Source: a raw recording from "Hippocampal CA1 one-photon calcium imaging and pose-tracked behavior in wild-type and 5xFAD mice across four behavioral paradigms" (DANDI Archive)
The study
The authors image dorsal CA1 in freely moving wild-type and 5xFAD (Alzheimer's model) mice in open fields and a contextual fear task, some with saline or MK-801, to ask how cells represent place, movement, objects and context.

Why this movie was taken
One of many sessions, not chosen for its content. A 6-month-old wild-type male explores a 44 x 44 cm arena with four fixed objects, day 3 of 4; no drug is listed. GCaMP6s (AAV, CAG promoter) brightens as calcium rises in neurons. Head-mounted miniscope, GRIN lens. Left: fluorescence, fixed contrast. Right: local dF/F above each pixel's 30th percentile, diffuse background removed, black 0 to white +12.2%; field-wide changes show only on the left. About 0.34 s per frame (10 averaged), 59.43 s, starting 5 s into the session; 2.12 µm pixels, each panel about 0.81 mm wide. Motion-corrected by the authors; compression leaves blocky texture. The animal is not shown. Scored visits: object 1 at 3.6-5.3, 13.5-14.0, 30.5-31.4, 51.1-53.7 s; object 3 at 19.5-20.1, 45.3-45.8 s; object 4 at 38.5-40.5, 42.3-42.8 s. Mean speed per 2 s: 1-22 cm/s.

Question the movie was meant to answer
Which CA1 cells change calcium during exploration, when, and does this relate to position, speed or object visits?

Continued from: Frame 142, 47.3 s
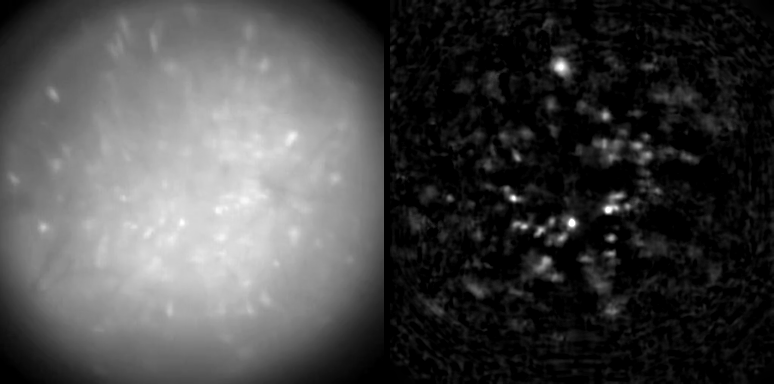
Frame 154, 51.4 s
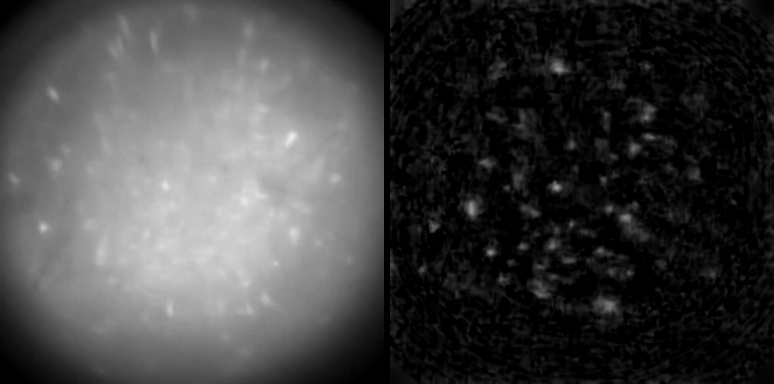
CA1 lets the ensemble active after the object 3 visit run down over about four seconds, reaching its sparsest somatic activity of the minute just as the mouse returns to object 1 (visit from 51.1 s, in a corner entered at 50.9 s). The compact cell beside the former elongated source stays bright to 48.0 s, then declines gradually and is almost gone by 51.4 s. The row lower on the right and the large upper source fade more slowly. Such smooth decay suggests that bursting has largely stopped while calcium clears, with unequal loads or residual spikes setting each cell's pace.

A few weaker cells join: a lower-left cell by 48.7 s and one low on the right, strongest near 49.0 s. Two blurred sources low in the field strengthen by 50.7 s, probably out-of-focus somata.

A compact central cell begins to rise by 50.4 s, a left-hand cell by 50.7 s, and a diffuse right-hand source follows. The first two start shortly before contact, so approach or location fits better than touch. The central cell lies within about 6 µm of the original strongest cell, at the spot that also lit up during the previous object 1 visit; it is the same cell or an overlapping neighbour. The broad glow dims as the mouse slows from 10 to 5 cm/s, consistent with falling neuropil activity.

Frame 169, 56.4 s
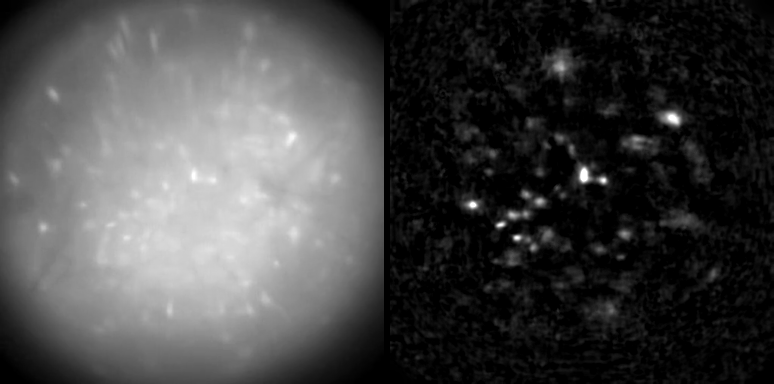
CA1 activates two strong cells and revives two familiar ones during the object 1 visit (51.1-53.7 s), while the mouse is almost still in the corner (mean 1 cm/s over 52-54 s), then adds a separate ensemble as it moves off. The left-hand cell, already rising at 51.4 s, is bright by 52.0 s. The upper-right cell climbs from about 52.0 s and is strong by 52.7-53.1 s, well into the visit, so arrival alone does not explain it. Both stay active at 56.4 s, although the upper-right one's raw signal has eased by about a quarter, so slow GCaMP6s decay may account for part of that persistence.

The compact central cell holds to 54.4 s, then fades. Above it, an elongated source climbs from 53.1 s and peaks near 54.1 s, at nearly the same spot as the elongated cell that followed the third object 1 visit. Both times this pair was active with the mouse at object 1 in a corner, which suggests a shared place or object signal.

Near them, another cell switches on by 54.7 s and becomes the brightest by 55.7 s, when a right-hand companion has joined. A thin strand above it may be a neurite or blurred, overlapping cells. Lower left of centre, a cluster of small cells builds by 55.7 s and sharpens by 56.4 s. These post-visit onsets suit departure, location or speed. The broad glow bottoms out at 53.7 s, then rises as the mouse accelerates.

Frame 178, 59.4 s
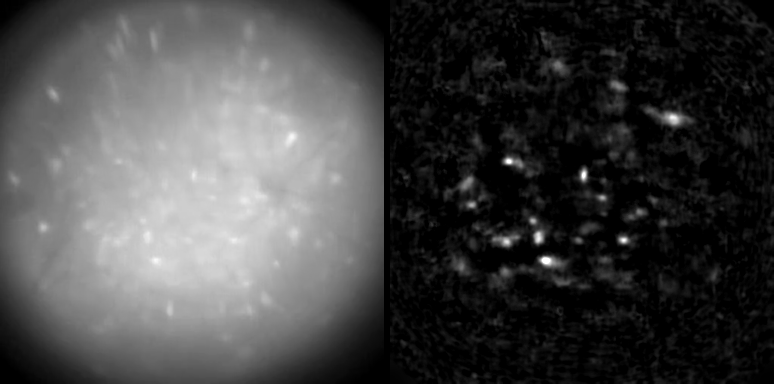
CA1 makes one last handover more than 4 s after leaving object 1, so place or running speed is a likelier driver than contact. The lower-left cluster and the central cell's right-hand companion fade through 57.8 s, as expected when bursting stops and calcium clears. The central cell stays bright until then and declines slowly. The left-hand cell from the visit also decays, while the upper-right cell persists, making a signal tied strictly to contact less likely.

A cell low in the field takes a small step at about 57.1 s, then surges between 57.8 and 58.4 s to become the brightest, consistent with a strong burst. It lies at the spot that burst at 8.1-8.4 and 44.7-45.3 s, so it is probably one cell driven by conditions that recur, and not by object visits. A compact cell to its right and a group to its left rise in the same interval, so shared input is possible. A cell higher on the left follows by 58.8-59.1 s. The broad glow dims by about 6% as the mouse slows from 14 to 5 cm/s, as expected if neuropil activity falls.

Over the minute, recruitment often preceded or followed contact, favouring place or movement over touch, but a cell pair active at object 1 in the corner on two visits keeps an object or corner signal open. Testing this needs the mouse's track.

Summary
Dorsal CA1 represents experience through small, changing sets of active neurons; many pyramidal cells in rodents fire mainly at particular places. Spike bursts admit calcium, which GCaMP6s reports with a fast rise and slow decay, here often several seconds. In this minute, few cells were strongly active at once and the active set kept changing. The strongest early cell was bright at 0 s, reactivated at 7.4-7.7 and 12.1-12.8 s, and decayed to half by about 18.5 s; its spot, or an overlapping neighbour, lit up again at 28.2, 31.2-31.6 and 50.4-54.4 s. A low cell burst at 8.1-8.4, 44.7-45.3 and 57.8-58.4 s. Other groups rose near 11 s, before object 3 (18.8 s), after it (20.8-21.5 s) and in a central pair (25.9-26.9 s). A left-of-centre group formed from about 35 s while the mouse was nearly still, and one member stayed active across both object 4 visits. New groups preceded and followed the second object 3 visit and the last object 1 visit. Neighbours often started at different moments, arguing against one synchronous burst. The field-wide glow followed running speed.

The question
Partly. The movie shows which sources changed and when: compare 0.0, 11.4, 26.9, 43.0 and 59.4 s, where the dominant cells differ. For speed, the broad glow rose and fell with the mouse's 2 s mean speed (rank correlation about 0.66, above every circular shift of the record), with its lowest level when the mouse stood at 1 cm/s (36-42 s). It did so more or less strongly in four other clips of moving mice (0.38-0.73), and stayed flat in a motionless mouse. The amount of bright somatic activity did not follow speed. For objects, many onsets came before contact (12.8, 18.8, 37.6, 44.3-45.0 s) or after it (5.7, 20.8-21.5, 54.7 s). The best object or place candidates are the spot of the strongest early cell, bright at all four object 1 visits but active elsewhere too; an elongated cell above it that surged around the end of the two object 1 visits made in a corner (31.2-31.9 and 53.1-54.1 s); and the cell active through both object 4 visits. The elongated cell's link to the visits is stronger than chance taken alone, but it is one of more than 200 sources and rests on a few visits. Position is known only as wall, centre or corner, so place fields cannot be mapped.

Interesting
1. The elongated cell and the spot beneath it became active together at object 1 in the corner on two visits 22 s apart, and both were bright around the first visit too. They may share a place field there, or signal the object. The recurrence is clear; the cause is a guess, and a 6 µm offset leaves open an overlapping neighbour. Mapping their transients onto the track, and moving object 1, would separate the two.

2. Several of the brightest raw sources show slow plateaus lasting 10 s or more instead of brief transients, such as a far-left cell from about 25 to 36 s; one at upper right changes little. They could be tonically active interneurons, overexpressing cells or slow baseline drift. The pattern is fairly sure; the identity is not. Longer recordings followed by histology for interneuron markers and nuclear GCaMP would help.

3. The glow tracked locomotion while sparse bursting continued during stillness. Raised calcium event rates in CA1 during running are known [PMC10641898], so summed population and neuropil activity is a likely source. Steady bright cells did not follow the fast changes, which argues against focus or illumination, but blood flow or brain movement could contribute, and part of the fall at 34-40 s may be optical. Two-photon imaging with a calcium-independent reference and LFP would separate these.

